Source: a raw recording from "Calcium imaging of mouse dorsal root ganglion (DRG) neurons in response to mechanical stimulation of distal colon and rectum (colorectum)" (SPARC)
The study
The authors image whole mouse dorsal root ganglia (DRGs), kept alive ex vivo and still connected to the colorectum, to characterise how colorectal sensory neurons respond to mechanical and chemical stimuli and where these neurons lie.

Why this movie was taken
It is one of many recordings across ganglia, mice and stimuli, not chosen for what it shows. It films an L1 DRG of a male mouse (22.8 weeks, zymosan group; treatment not described). VGLUT2 sensory neurons express the calcium sensor GCaMP6f (brighter when calcium rises); widefield. Judging from the file name, the stimulus is probably graded colorectal distension (15 to 60 mmHg); onset times are not recorded. Only a small share of a ganglion's neurons serve the colon. Top: fluorescence, reduced in size. Bottom: same field, aligned, each spot's rise over baseline relative to its surroundings (black none, white 6%), lightly smoothed; whole-field changes are hidden, and movement, focus shifts or debris can light it up. There are 175 frames over about 35 s (timing from this mouse's other recordings), one in 12 kept, so brief events can be missed. Scale unknown.

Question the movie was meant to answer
Do any neurons in this ganglion change their calcium signal during the recording, and if so which, when and for how long?

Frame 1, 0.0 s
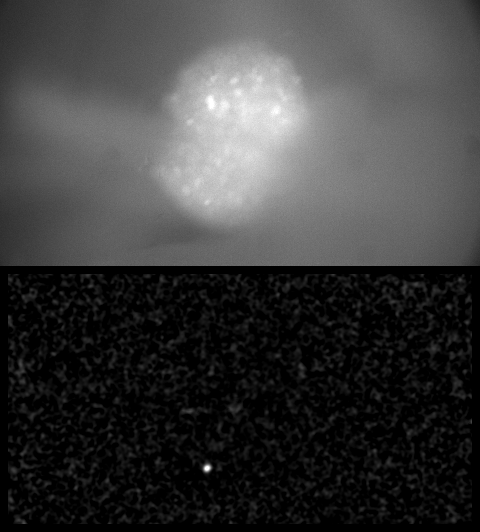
This dorsal root ganglion houses the cell bodies of sensory neurons, each with one axon that splits toward the periphery and the spinal cord. In colonic afferents, wall stretch opens mechanically gated channels in the endings; spikes travel centrally, can invade the soma and open voltage-gated calcium channels there. GCaMP6f reports that calcium entry, rising quickly and decaying over hundreds of milliseconds after brief firing, so sustained brightness implies repeated firing or slow calcium clearance. The probable distension should engage only a few cells, since most L1 neurons serve other targets.

The ganglion is mostly quiet now. Many VGLUT2 somata stand out against the diffuse glow of deeper, out-of-focus tissue, but their resting brightness mixes sensor expression, depth and resting calcium, so the brightest cells are not necessarily active. One small soma near the ganglion's lower margin is the exception: it is only modestly bright in raw fluorescence, yet its signal is clearly above its own baseline, while its neighbours stay near noise. Its calcium is probably already raised as recording begins. Without an onset time, I cannot tell ongoing spontaneous firing from an early response to stretch, and later frames must show whether the signal decays or recurs.

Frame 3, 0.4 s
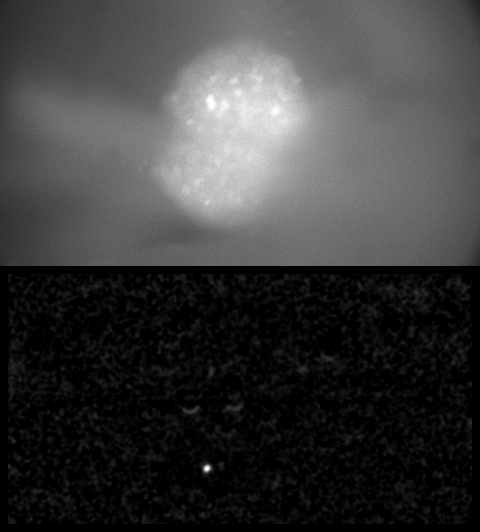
The small soma near the ganglion's lower margin keeps its calcium raised, and no other neuron clearly joins it. Its GCaMP6f signal stays well above baseline in all three sampled frames, with no clear fall over 0.4 s in raw fluorescence. A single brief spike would probably have begun to fade by now, so continued firing that refills the soma with calcium, or slow clearance after an earlier burst, fits better. The rise display tops out at 6%, however, so a small decline above that level could be hidden, and 0.4 s is too short to choose between these explanations.

Faint curved bands lie across the ganglion's waist. They are arcs rather than filled round somata, and the tissue has not measurably moved, so they are probably fixed marks in the optical path and not calcium activity. Nothing here establishes that a distension has begun.

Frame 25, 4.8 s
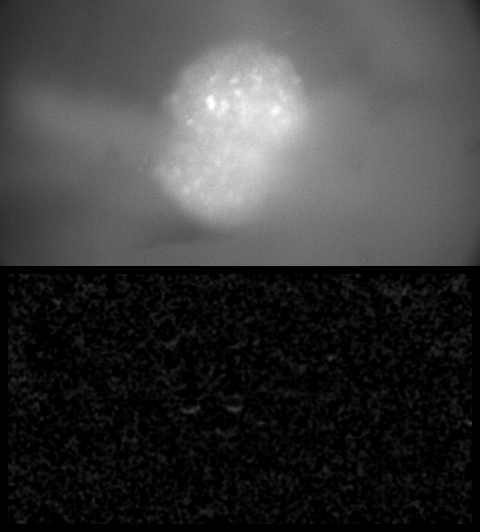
The small soma near the lower margin clears most of its raised calcium. Its raw GCaMP6f signal falls from the first second, is about halfway down by 2.4 s and leaves the rise display close to noise by 4.8 s, although raw fluorescence still holds a small remainder. The neighbours look unchanged, so a focus shift is unlikely. The fall is not smooth: the signal climbs briefly at 2.6–3.0 s before declining again, so the cell probably fired a few more spikes while clearing.

This course over seconds outlasts the usual decay after one spike. Probably a burst before or around the start loaded the soma, and membrane pumps, the endoplasmic reticulum and mitochondria then removed the calcium while firing tapered off. Without a stimulus time, the end of a spontaneous burst and an adapting response to stretch both remain possible.

No other neuron clearly responds. The curved bands at the waist persist as the soma fades, as fixed optical marks would.

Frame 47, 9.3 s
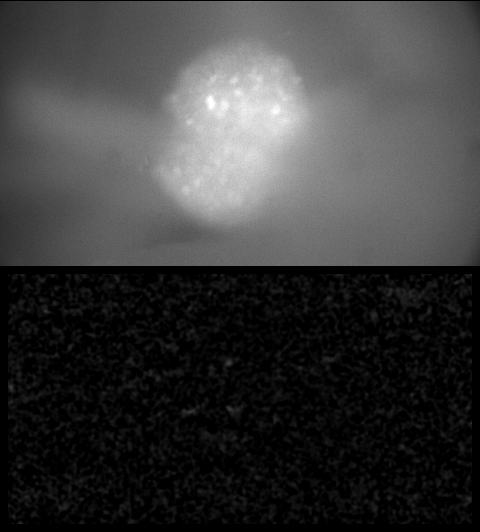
The ganglion stays almost silent over these 4.5 s, but two weak calcium events show that it is not wholly at rest. The small soma near the lower margin rises faintly again from about 5.8 to 7.4 s, before sinking to noise by about 8 s. A few spikes could add this much calcium without rebuilding the first load. Single spikes elsewhere could go unseen, because their small somatic transients may fall between sampled frames.

From about 8.6 s a faint compact spot stands above noise among the bright somata of the larger, upper lobe. It peaks near 9.0 s and is still visible at 9.3 s, with a small matching rise in raw fluorescence, so it lasts longer than a single noisy frame. A neuron at the same place fires strongly in another recording of this ganglion, made during mucosal flow, so this is probably a small real transient in that cell.

The tissue drifts very slightly from about 6.8 s, too little to explain either event. Whether a weak first pressure step has begun cannot be told from this alone.

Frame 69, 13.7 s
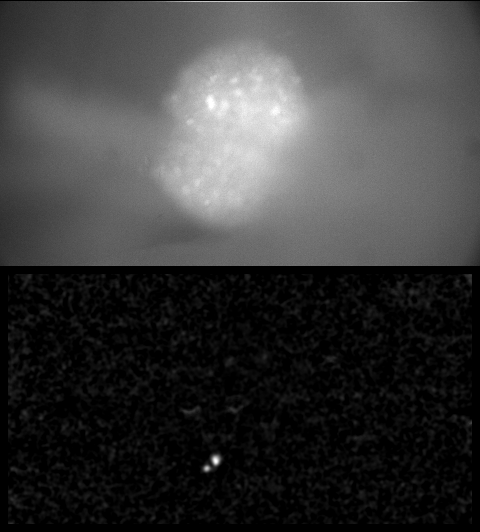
Two neighbouring neurons in the lower lobe now raise their calcium, one after the other. The first starts at about 10.5 s, is strong by 11.1 s and stays high through 13.7 s. This probably reflects repeated spikes reopening somatic calcium channels faster than pumps clear the calcium; raw fluorescence peaks near 12.5 s and has eased a little by 13.7 s, a decline the 6% display largely hides. The second, closer to the lower margin, appears at about 11.9–12.1 s, dips slightly at 12.7 s and strengthens by 13.7 s. It also becomes a distinct soma in raw fluorescence, and it sits at the position of the neuron active at the start, so that cell is firing again.

The tissue settles back slightly at about 10.5 s, just as the first neuron begins, so a response to pressure release is possible but rests on one coincidence. Staggered onsets would fit colonic afferents with different stretch thresholds, and spontaneous firing remains possible. Stronger coupling between satellite glia, reported after colonic inflammation [PMC4602093], is a more speculative link.

The upper-lobe spot fades by about 10.1 s, a small transient of some 1.5 s.

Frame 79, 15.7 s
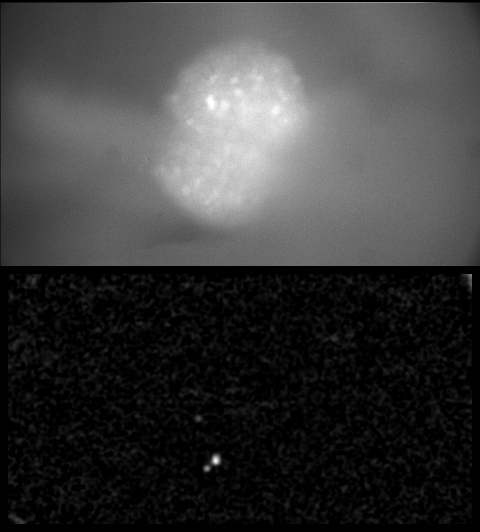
The two lower-lobe neurons now diverge. The first still holds its GCaMP6f signal well above baseline at 15.7 s, over 4 s after it became strong, although raw fluorescence has fallen by roughly a fifth to a quarter from its peak. So long an elevation probably needs repeated spikes to replace the calcium its pumps remove, at a rate that is slowing. The second neuron, nearer the margin, fades from about 14.3 s to a low near 15.3 s, then turns upward by 15.7 s. Its firing probably paused long enough for clearance to outpace entry. Because the neighbours separate in time, a shared focus shift or tight coupling between them is less likely than independent firing.

A small third neuron, just below the waist, gives a compact signal from about 14 s that is clearest at 15.1–15.3 s and weaker by 15.7 s. Its soma brightens at the same place in raw fluorescence while the nearby optical mark fades, and a neuron at this position fires in another recording of the ganglion that has no tissue movement. This is therefore a real, modest calcium transient, probably from several spikes.

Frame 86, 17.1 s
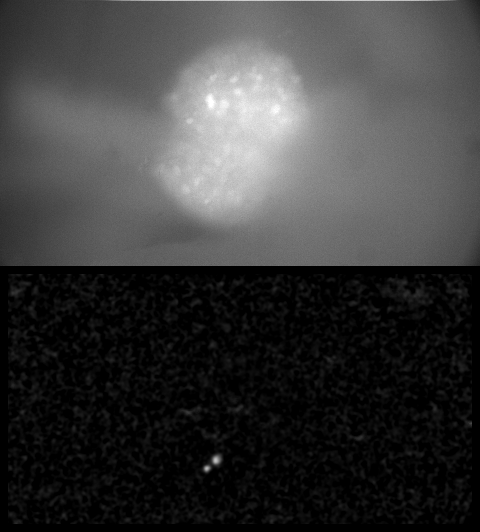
The neuron nearer the margin fires again. Its GCaMP6f signal climbs from 15.5–15.7 s, matches its neighbour at about 16.1 s, peaks at 16.5 s and has lost nearly a third of its displayed height by 17.1 s. Probably a fresh group of spikes reopened somatic calcium channels before the previous load had cleared, and clearance is now ahead again. Because it sits where the cell active at the start lay, the same neuron fires in separate bouts.

The first neuron weakens modestly over the same interval but stays well above baseline, and is again slightly brighter than its neighbour at 17.1 s. Its spiking has probably slowed rather than stopped; adaptation to a held stretch could do this, but so could waning spontaneous firing. Opposite changes in adjacent cells again argue against a shared focus shift and for separate spike trains.

The small neuron below the waist fades towards noise by about 16.5 s, so its transient lasted roughly 2–2.5 s. The tissue, which had drifted slightly since about 12.7 s, settles back at 16.9–17.1 s. Release of a low colonic pressure could do this, but no cell clearly changes with it.

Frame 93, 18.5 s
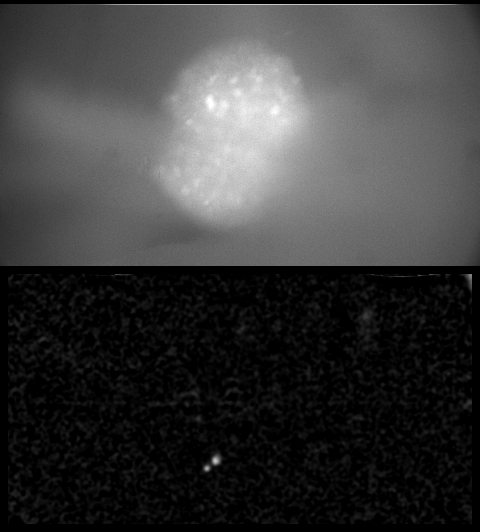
The two lower-lobe neurons stay calcium-loaded. The first holds its GCaMP6f signal well above baseline, now about 7 s after it became strong, so its spiking probably continues at a rate that roughly balances clearance. The neuron nearer the margin keeps unloading to a low at about 17.7 s, then turns upward and is clearly brighter again by 18.5 s, so a few more spikes probably interrupted its recovery. At 18.5 s the small neuron below the waist also becomes faintly visible.

The ganglion itself jumps between 18.3 and 18.5 s, leaving an empty strip along the field edge after alignment, while its somata keep their sharpness, so this is sideways movement rather than a focus change. The tissue jumps at nearly the same time in another distension recording of this ganglion but not during mucosal flow. A timed pressure step that tugs the ganglion is therefore the likeliest cause, though no pressure trace confirms it. The marginal neuron's upturn began slightly before the jump in this time-smoothed signal, so I cannot say the step drove it. The diffuse glow beyond the upper lobe lies outside the ganglion and is not neuronal somatic calcium.

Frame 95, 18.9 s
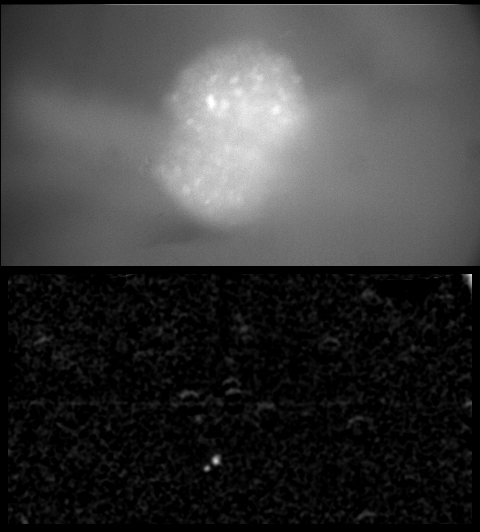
Three lower-lobe neurons now carry raised calcium. The first holds its GCaMP6f signal almost unchanged through 18.9 s, so its calcium entry probably still keeps pace with clearance. The neuron nearer the margin reaches a small peak at about 18.7 s and has begun to fall by 18.9 s, as expected of a few added spikes. The small neuron below the waist strengthens over the same 0.4 s, at the place where it fired some 4 s earlier, so it is probably starting a second bout.

The ganglion stays displaced, and similar arcs strengthen together both within it and well outside it. Their matching shape beyond the ganglion fits fixed marks in the optical path, exposed as alignment follows the moving tissue, and the compact spot of the small neuron keeps its own shape and position beside them. A held pressure step could keep the tissue displaced; if so, the marginal and small neurons brighten close to its onset, but one coincidence does not show cause.

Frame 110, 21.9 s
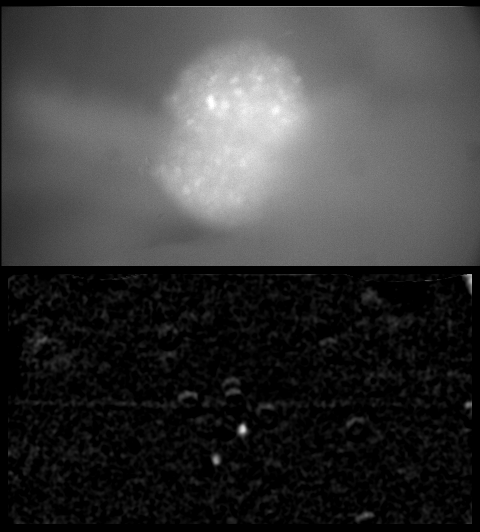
A new neuron in the lower lobe, between the waist and the first active cell, fires abruptly. Its GCaMP6f signal is absent at 21.3 s, just visible at 21.5 s and strong by 21.9 s, and a distinct soma brightens in raw fluorescence. A rise within about half a second suits a burst of spikes opening somatic calcium channels; firing may or may not continue. It begins about 3 s after the tissue was displaced, while the displacement is still held. Delayed recruitment during a sustained pressure step is possible, but so is spontaneous firing.

The neuron nearer the margin clears its calcium by about 20.5 s, so its added spikes have stopped. The first neuron remains raised some 11 s after becoming strong, with small ups and downs and somewhat weaker by 21.9 s, consistent with slower spiking.

The small neuron below the waist holds its signal until about 21 s, then fades while the arcs persist. That separates it from the optical marks and gives it a second bout of about 2.5 s.

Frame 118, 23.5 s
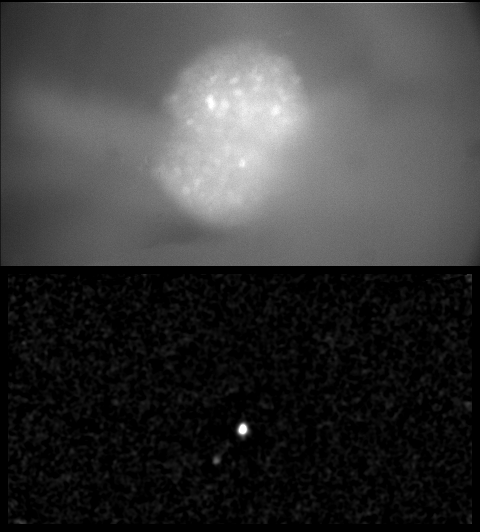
The newly recruited neuron loads with calcium until about 22.9 s, then levels off. Its GCaMP6f signal reaches the display ceiling by 22.1 s, but raw fluorescence keeps climbing for another 0.8 s and has at most just begun to fall by 23.5 s. In raw fluorescence its soma is one of the clearest in the lower lobe. A single spike would already be fading, so this neuron is probably firing repeatedly, with entry and clearance now near balance.

The first neuron, which had held a slowly sagging plateau, drops faster from about 22.7 s and is faint by 23.5 s, about 12 s after becoming strong. Its spiking has probably slowed sharply or stopped. The neuron nearer the margin stays quiet, and the small cell below the waist is back at noise.

The tissue moves back at 23.3–23.5 s and the arcs vanish, about 5 s after the jump. Colonic afferents in a similar preparation were tested with 5 s pressure steps [PMC6513768], so this probably marks the end of one. The first neuron's fall begins slightly earlier, and the recruited neuron survives the shift, so neither signal is a simple movement effect.

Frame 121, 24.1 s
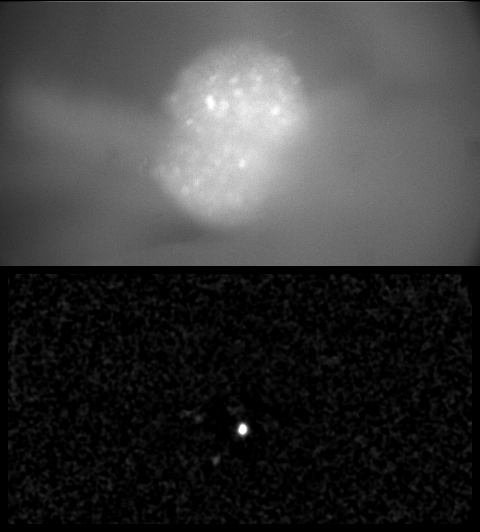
The recruited lower-lobe neuron stays heavily calcium-loaded but has begun to unload. The rise display still sits at its ceiling through 24.1 s, yet raw fluorescence has slipped slightly from its 22.9 s peak, so clearance has probably edged ahead of calcium entry. That decline starts close to the tissue's return, as an afferent would behave if pressure fell, but ordinary adaptation would look the same.

The first neuron remains faintly above baseline and perhaps a little weaker. Its earlier steep fall has become a slow tail, which could be residual calcium leaving through pumps and internal stores or a few remaining spikes. The neuron nearer the margin stays silent.

The small neuron below the waist emerges again at 24.1 s. The tissue stays still between 23.7 and 24.1 s, so movement does not explain this; a few spikes probably start a third bout.

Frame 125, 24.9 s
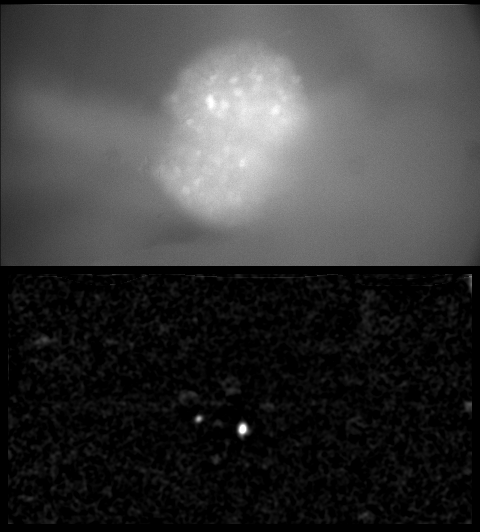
The small neuron below the waist fires its third and strongest bout so far. Its GCaMP6f signal, weak at 24.1 s, strengthens to a compact spot by 24.7 s and peaks at about 24.9 s, while its small soma brightens at the same place in raw fluorescence. A build-up over about 0.8 s suits several spikes adding calcium faster than it is cleared. The tissue is still until 24.9 s, so this rise precedes the next movement and cannot be triggered by it.

The recruited neuron stays at the display ceiling, but raw fluorescence is now about a fifth below its peak, so it is losing calcium and its spiking has probably slowed. The first neuron sinks nearly to noise, as expected of clearance with little new firing.

At 24.9 s the ganglion starts to move again, about 1.5 s after it settled back. A very faint patch appears at the same moment between the small neuron and the recruited one, too early to separate from the movement.

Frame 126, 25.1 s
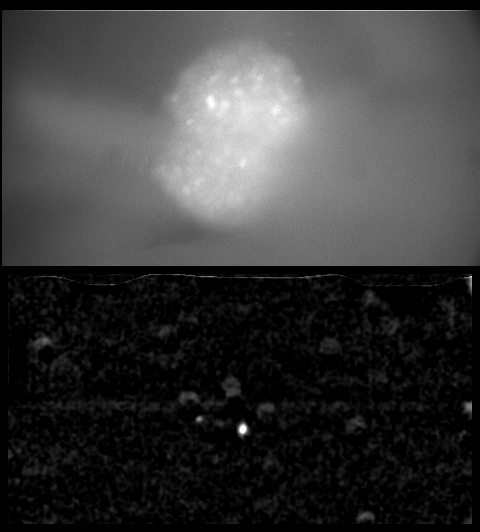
Calcium falls in two neurons within these 0.2 s. The small neuron below the waist loses part of its GCaMP6f signal, its spot shrinking and dimming but staying above noise. Clearance after a short burst could begin this quickly, yet the ganglion jumps further and the dark trough beside a strengthening arc now reaches the spot's edge, so movement could account for some of the apparent loss.

The recruited neuron still fills the display ceiling, but raw fluorescence is now more than a quarter below its peak, so its calcium is clearly leaving faster than it enters and its spiking has probably slowed.

The displacement at 25.1 s is the largest so far, roughly twice the previous one. Growing steps would fit graded distension of the colorectum, with the strongest pressure now tugging the tissue hardest. The new patches that appear inside and outside the ganglion together are fixed optical marks rather than recruited neurons; the faint patch between the small neuron and the recruited one continues to rise with them.

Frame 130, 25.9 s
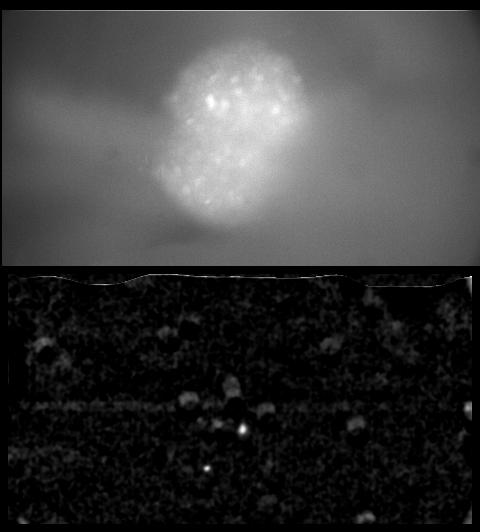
A neuron near the lower margin starts a new calcium rise within a second of the large tissue displacement, while the recruited lower-lobe neuron keeps unloading. The marginal cell's GCaMP6f signal first lifts at 25.5 s and is strong by 25.9 s, when a small, sharp soma also brightens in raw fluorescence, so this is real calcium entry, probably from a fresh burst of spikes. It sits at the position of the cell active earlier, silent for about 5 s. Its place in time after the displacement would fit a response to a stronger pressure step, though spontaneous recurrence is not excluded.

The recruited neuron has dropped to roughly half its peak in raw fluorescence by 25.9 s, and its display signal now falls below the ceiling too. Its spiking has probably slowed greatly, letting clearance dominate.

The small neuron below the waist fades almost to noise, although the adjacent trough may hide a remainder. The patch between it and the recruited cell, over an already visible soma, keeps strengthening while the optical marks have nearly levelled off, so a growing calcium load is likelier than movement alone.

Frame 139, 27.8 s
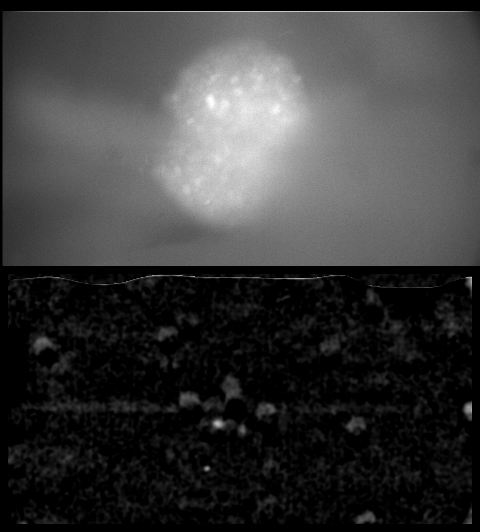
Calcium activity now shifts between lower-lobe neurons: two clear their load while a neighbour gains one. The recruited neuron's GCaMP6f signal keeps falling and is weak by 27.8 s, with most of its load gone about 6 s after the bout began. Its spiking has probably stopped or nearly so. The marginal neuron peaks at about 26.3 s and then falls to roughly half by 27.8 s. A burst of about a second followed by clearance fits this course.

The patch between the recruited cell and the small neuron below the waist strengthens until about 27.4 s and then holds. Its soma also brightens in raw fluorescence, while nearby optical marks change much less, so gradual calcium entry from repeated spikes is likely, with some contribution from movement. It began to rise as the tissue was displaced and holds while the displacement is held, as a stretch-sensitive neuron would.

The marginal and slow neurons thus both begin within about a second of the displacement but follow different courses. Different adaptation in two afferents sharing a stimulus could explain this, as could chance overlap of independent firing.

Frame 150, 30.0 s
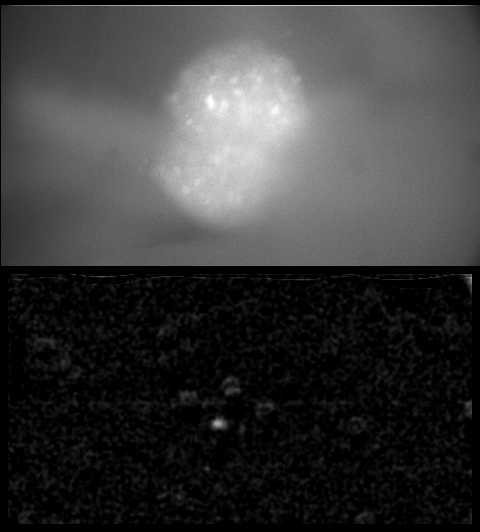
The neuron between the recruited cell and the small neuron below the waist holds a sustained calcium load while the tissue stays displaced. Its GCaMP6f signal creeps up until about 29.6 s and begins to drop at 30.0 s, when the tissue shifts back and most optical marks collapse. The signal survives that shift, so calcium entry is real; repeated spikes have probably balanced clearance for about 2–3 s. The displacement lasted about 5 s, again the length of one pressure step, and release may be lowering this neuron's drive.

The marginal neuron fades more slowly than its rise, reaching noise at about 29.6 s, and lifts slightly at 30.0 s. The small neuron below the waist fires a weak bout at 28.2–29.2 s while the marks hardly change; its spot is displaced very slightly by the adjacent trough but lies at its usual place.

Another neuron, farther into the lower lobe, fires once: a compact signal appears abruptly at 28.4 s in raw fluorescence and is gone by about 29.0 s. A jump within one frame and decay over roughly half a second suit one spike or a very short burst.

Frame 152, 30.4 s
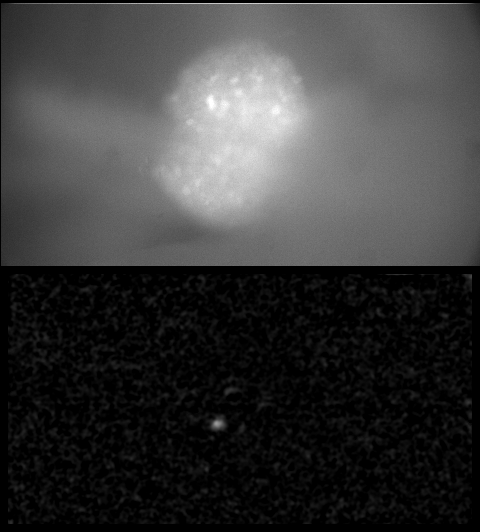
The neuron between the recruited cell and the small neuron below the waist loses part of its calcium signal as the tissue settles back. Its GCaMP6f signal is about a quarter below its 29.6 s level by 30.4 s, yet remains compact over an already visible soma. Its spiking has probably slowed with the release of pressure, though some of the fall may be the movement component disappearing with the optical marks. What remains outlasts the marks, apart from a faint arc at the waist, so a real calcium load persists.

The marginal neuron shows a small new lift at 30.0–30.2 s and weakens by 30.4 s. It had reached noise just before, so this is probably a spike or two near the tissue's return rather than the tail of its last bout. The recruited neuron keeps only a faint residue, and the small neuron below the waist is just emerging from noise. The return of the tissue therefore recruits no strong response and does not abruptly silence the loaded neuron.

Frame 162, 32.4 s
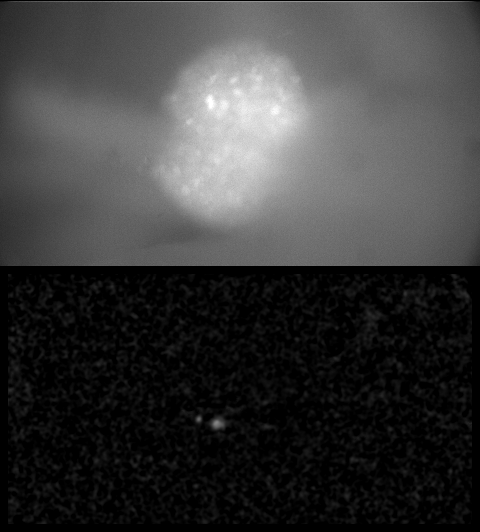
The small neuron below the waist, beside the calcium-loaded cell, fires another bout while the loaded cell slowly unloads. Its GCaMP6f signal appears at about 30.6 s, climbs to a peak near 31.8 s, and is clearly falling by 32.4 s. A rise over about a second, rather than one abrupt jump, suits several spikes adding calcium before clearance takes over. It lies at the position of the earlier bouts below the waist and of the weak one at 28.2–29.2 s, so these are recurrent bouts of one cell. This bout starts after the tissue has settled and the optical marks are nearly gone, so neither movement nor a held stretch explains it; spontaneous firing or an after-discharge is likelier.

The loaded neuron eases further until about 31 s and then holds, well above baseline. Its spiking has probably slowed without stopping, although slow clearance could contribute. The other previously active neurons stay quiet.

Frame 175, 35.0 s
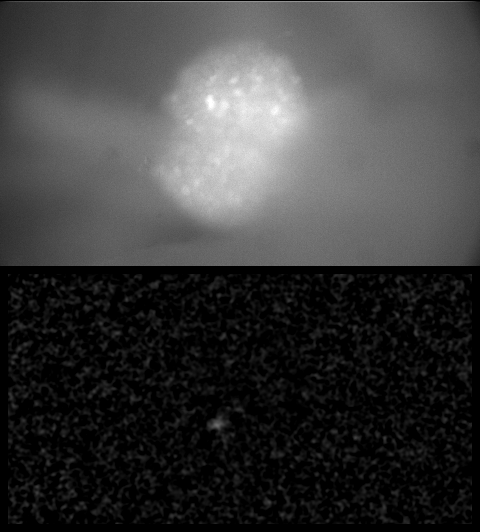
The small neuron below the waist finishes its bout while the loaded cell beside it stays calcium-loaded to the end. The small cell's GCaMP6f signal falls until about 32.8 s, lifts weakly at 33.2–33.6 s and is gone by about 34.2 s, so a few late spikes probably delayed its recovery. The loaded neuron weakens only slightly, about 10 s after its signal first appeared and 5 s after the tissue settled back. Slow repeated spiking or slow clearance could prolong it. Its ragged outline at 35.0 s comes with more noise everywhere, so it is not a change in the cell.

Across the recording, five lower-lobe neurons show convincing calcium changes: the marginal cell, its neighbour, the abrupt responder, the slow cell and the small cell below the waist. Another lower-lobe neuron probably fired once at 28.4 s, and one upper-lobe neuron gave at least one weak transient. The tissue was displaced in growing steps ending at about 10.5, 17, 23.4 and 30 s, which probably mark graded distension. Some onsets fit those steps, others fall outside them, so stretch responses and spontaneous firing probably mix.

